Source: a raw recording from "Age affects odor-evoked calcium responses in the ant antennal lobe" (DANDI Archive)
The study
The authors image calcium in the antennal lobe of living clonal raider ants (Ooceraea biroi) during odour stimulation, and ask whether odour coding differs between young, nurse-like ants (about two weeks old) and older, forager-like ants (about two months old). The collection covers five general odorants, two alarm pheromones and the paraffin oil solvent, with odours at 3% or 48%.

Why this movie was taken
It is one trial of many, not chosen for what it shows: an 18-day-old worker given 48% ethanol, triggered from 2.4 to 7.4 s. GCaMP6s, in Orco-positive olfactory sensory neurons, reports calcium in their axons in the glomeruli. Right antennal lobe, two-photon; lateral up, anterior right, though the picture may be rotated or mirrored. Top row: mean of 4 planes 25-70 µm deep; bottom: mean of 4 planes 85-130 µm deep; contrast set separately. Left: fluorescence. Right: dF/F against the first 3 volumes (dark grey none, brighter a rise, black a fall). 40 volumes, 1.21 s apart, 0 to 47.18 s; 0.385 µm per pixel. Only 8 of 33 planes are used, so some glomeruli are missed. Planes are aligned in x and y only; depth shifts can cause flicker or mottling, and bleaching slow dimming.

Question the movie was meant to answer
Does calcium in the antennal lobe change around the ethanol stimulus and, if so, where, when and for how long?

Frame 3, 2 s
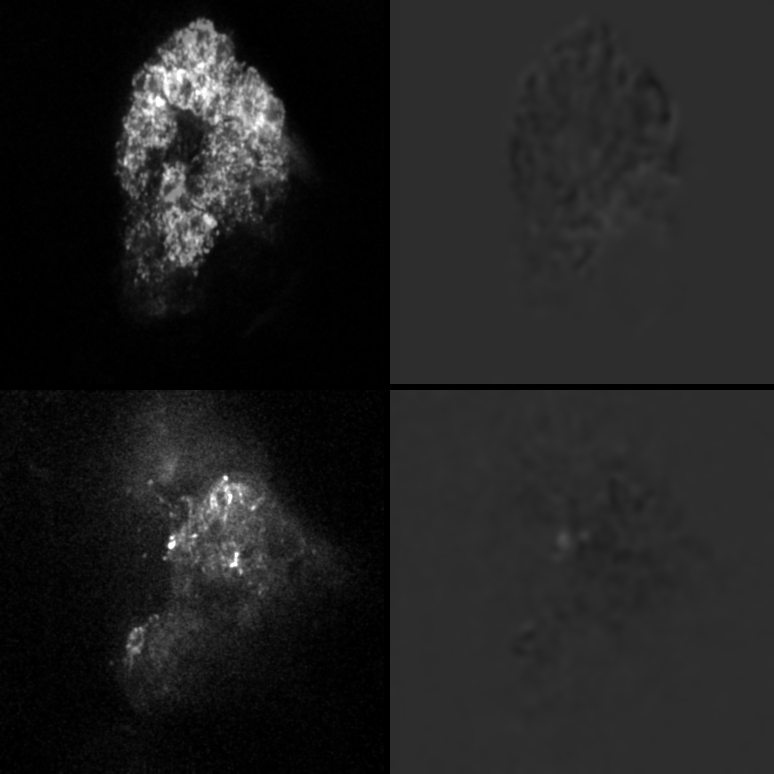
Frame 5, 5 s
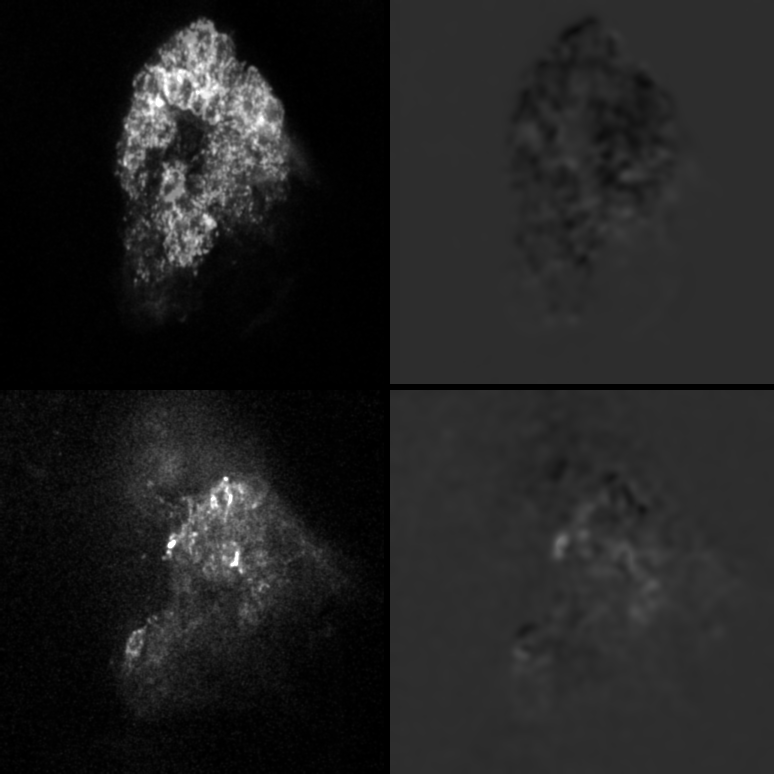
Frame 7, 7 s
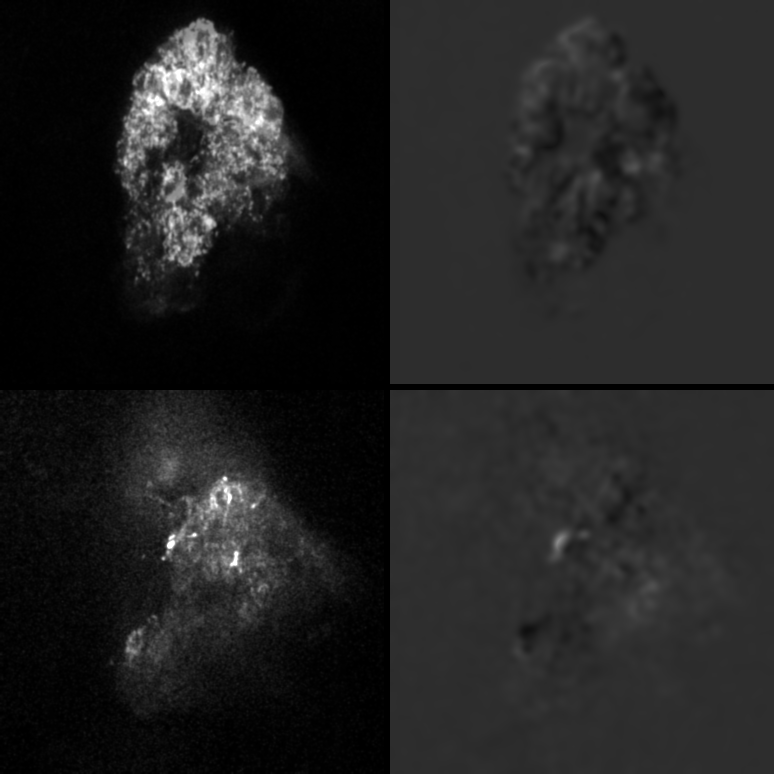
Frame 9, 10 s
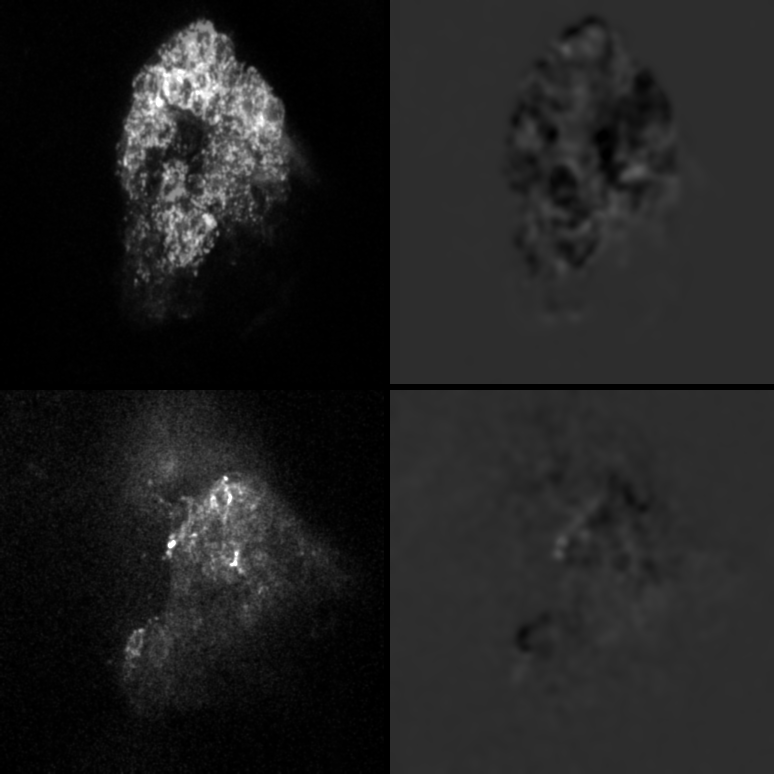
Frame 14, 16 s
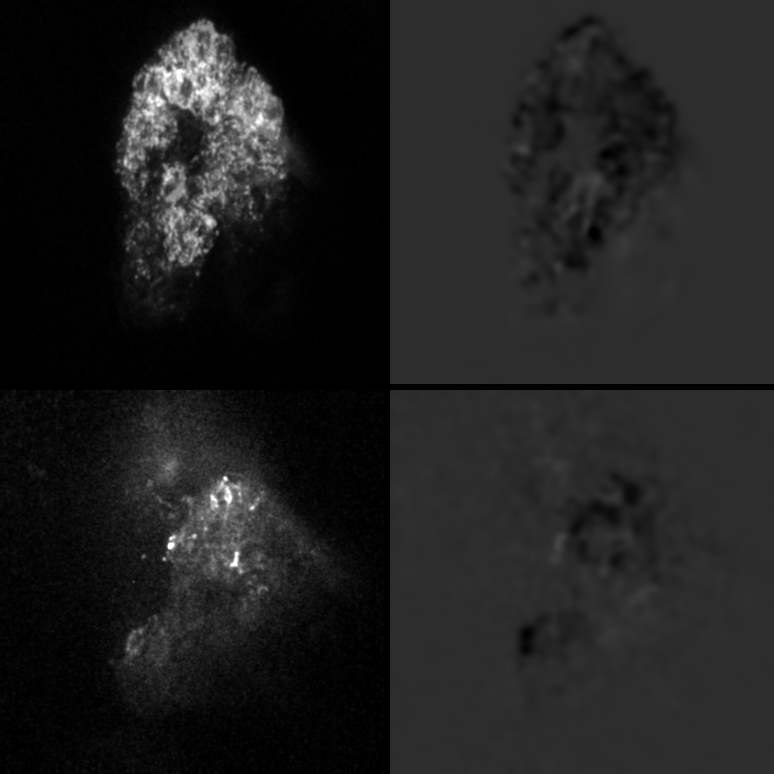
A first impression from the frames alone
One compact sensory input rises with ethanol and outlasts the lateral-shell rise. Seen: a compact spot starts rising at about 6 s, peaks near 24% dF/F at about 8 s, then steps down to below baseline by 16 s, while the lateral shell is largely back by 10 s. Established: convergence of same-receptor axons can make one glomerulus respond alone, and GCaMP6s decays over seconds. Inference: a few Orco neurons may carry a focal ethanol signal with slower calcium clearance than the broad lateral rise. It lies at a border that becomes a streak beside a dark zone by 10 s, so displacement remains a strong rival.

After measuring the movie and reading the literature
Bright spot follows tissue movement; smell response unproven
In one recording from one ant, a spot about 5 micrometres wide in the smell centre brightens by about a fifth around an ethanol puff, but its brightness follows small tissue movements, and a second recording of the same ant does not show a movement-independent or long-lasting response.

Two decisive tests could not be run: registration in depth, and a paraffin oil trial of this ant. A third, repeating the movement test in the same ant's second ethanol trial, came out against the finding. The claim is therefore narrowed to one trial of one ant, cause undecided.

Each glomerulus gathers axons that share a receptor (established), so a single spot can brighten alone. The spot is seen: a disc 5.4 µm across rises from frame 6, plateaus at +14 to +21% through frame 9, is +5% at frame 13 and below baseline at frame 14. Its peak is at 9.7 s, one frame later than stated. It outlasts the lateral tip, which is +9% in frames 7-8 and +3% in frame 9. It is one of 11 bright patches at frame 8, and later mottling gives rises as large.

Spot brightness follows vertical tissue displacement (r=0.88), and the fall at frame 14 is a displacement step. In the repeat trial the site rises 21-31% in two frames only, those with the largest upward flow; a pre-odour frame with similar flow already shows +18%, and regression leaves -5%. The long decay is thus in 1 of 2 ethanol trials.

Movement in the plane does not explain all of the main trial. Simulated shifts give 2-6%, warping leaves +7 to +16% and regression leaves +12 to +17%. But the regression fails its positive control, removing responses that are plainly real, so it cannot decide. One off-odour frame with similar flow reaches +11% and another only +0.3%. The deep slab brightens rather than dims in frames 5-8, but noisily and earlier than the spot. The local pattern matches the repeat best in frames 8-9, as either odour response or valve-locked movement would.

The processing could have produced this. Each panel averages four planes 15 µm apart, aligned only in x and y, against a three-volume baseline, so a small depth shift at a lobe edge can brighten a spot without a visible matching loss.

I put movement alone at 0.48 and a calcium contribution at 0.45: effectively undecided, with movement slightly ahead because of the repeat. Cause, receptor and clearance are untested. The nearest paper opened is the source, which counts ethanol-activated glomeruli and excludes some trials for motion; prolonged glomerular responses are known in flies. Nothing is established as new.

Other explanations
1. A weak focal calcium rise in one glomerulus or a few, distorted by movement: 0.45.
FOR: the residuals listed above; the local pattern of frames 6-12 matches the repeat best in frames 8 and 9 of 40 (r=0.79, 0.74; next 0.40 at 25 px radius; 0.74, 0.67, next 0.56 at 35 px); the site brightens with 3-hexanone.
AGAINST: the repeat leaves nothing positive after regression; its two matching frames are those with the largest upward flow. Movement locked to the valve would repeat in the same way.
Slow clearance as a property of this input: not supported.

2. Calcium response to airflow or solvent, about 0.05: not testable here. The paper states that each ant showed a constant baseline to paraffin oil first.

3. Chance choice of one patch among many, about 0.02: many patches vary, and the spot is not the lobe's largest residual (12.4 against a maximum of 15.2%).

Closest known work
Nearest opened: PMC11265976 (passages). Same dataset; ethanol activates countable glomeruli, and motion artefacts are acknowledged. It differs in that this spot and its decay are not discussed in the passages read.

PMC5960692 (passages opened): Drosophila sensory axons show 'on', 'off' and 'prolonged' glomerular responses. Same kind of timing difference; different animal and 10 s odours.

Search abstracts only: PMC2841603 (Camponotus odour patterns), PMC8691435 (clean air activates honey bee glomeruli).

PMC10334690 (Hart et al. 2023): not in the open collection, not read.

Left as new: nothing established.

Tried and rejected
TESTS NEEDED. (a) Registration in depth using all 33 planes: cannot be run, only two slab means are given. (b) Paraffin oil trial of this ant: not available. (c) Same movement regression in the repeat: run in a check, came out against calcium (-1% in frames 6-12, -5% in frames 8-9). (d) Positive control for that regression: run in a check, FAILED. It turns a clear +83 to +94% response in rec_16036639 into about -60%, and the 3-hexanone rise at this site into -4%. Real calcium changes bias the flow, so the regression can neither prove nor exclude a response; its residuals are kept only as weak evidence.

The deep-slab test is also weak: baseline frames there vary from -5 to +10%, the rise starts in frame 5, earlier than the spot, and it is -8% in frame 10.

Displacement matching has only two off-odour frames near the right flow (+0.3 and +11%).

Rejected as causes: saturation; bleaching, which only dims; rigid in-plane shift alone. Late-frame principal components left the spot at 19-20% here but also weaken the 3-hexanone response at the site, so they are not decisive. Whole-lobe matching between the ethanol trials was weak (r=0.18).

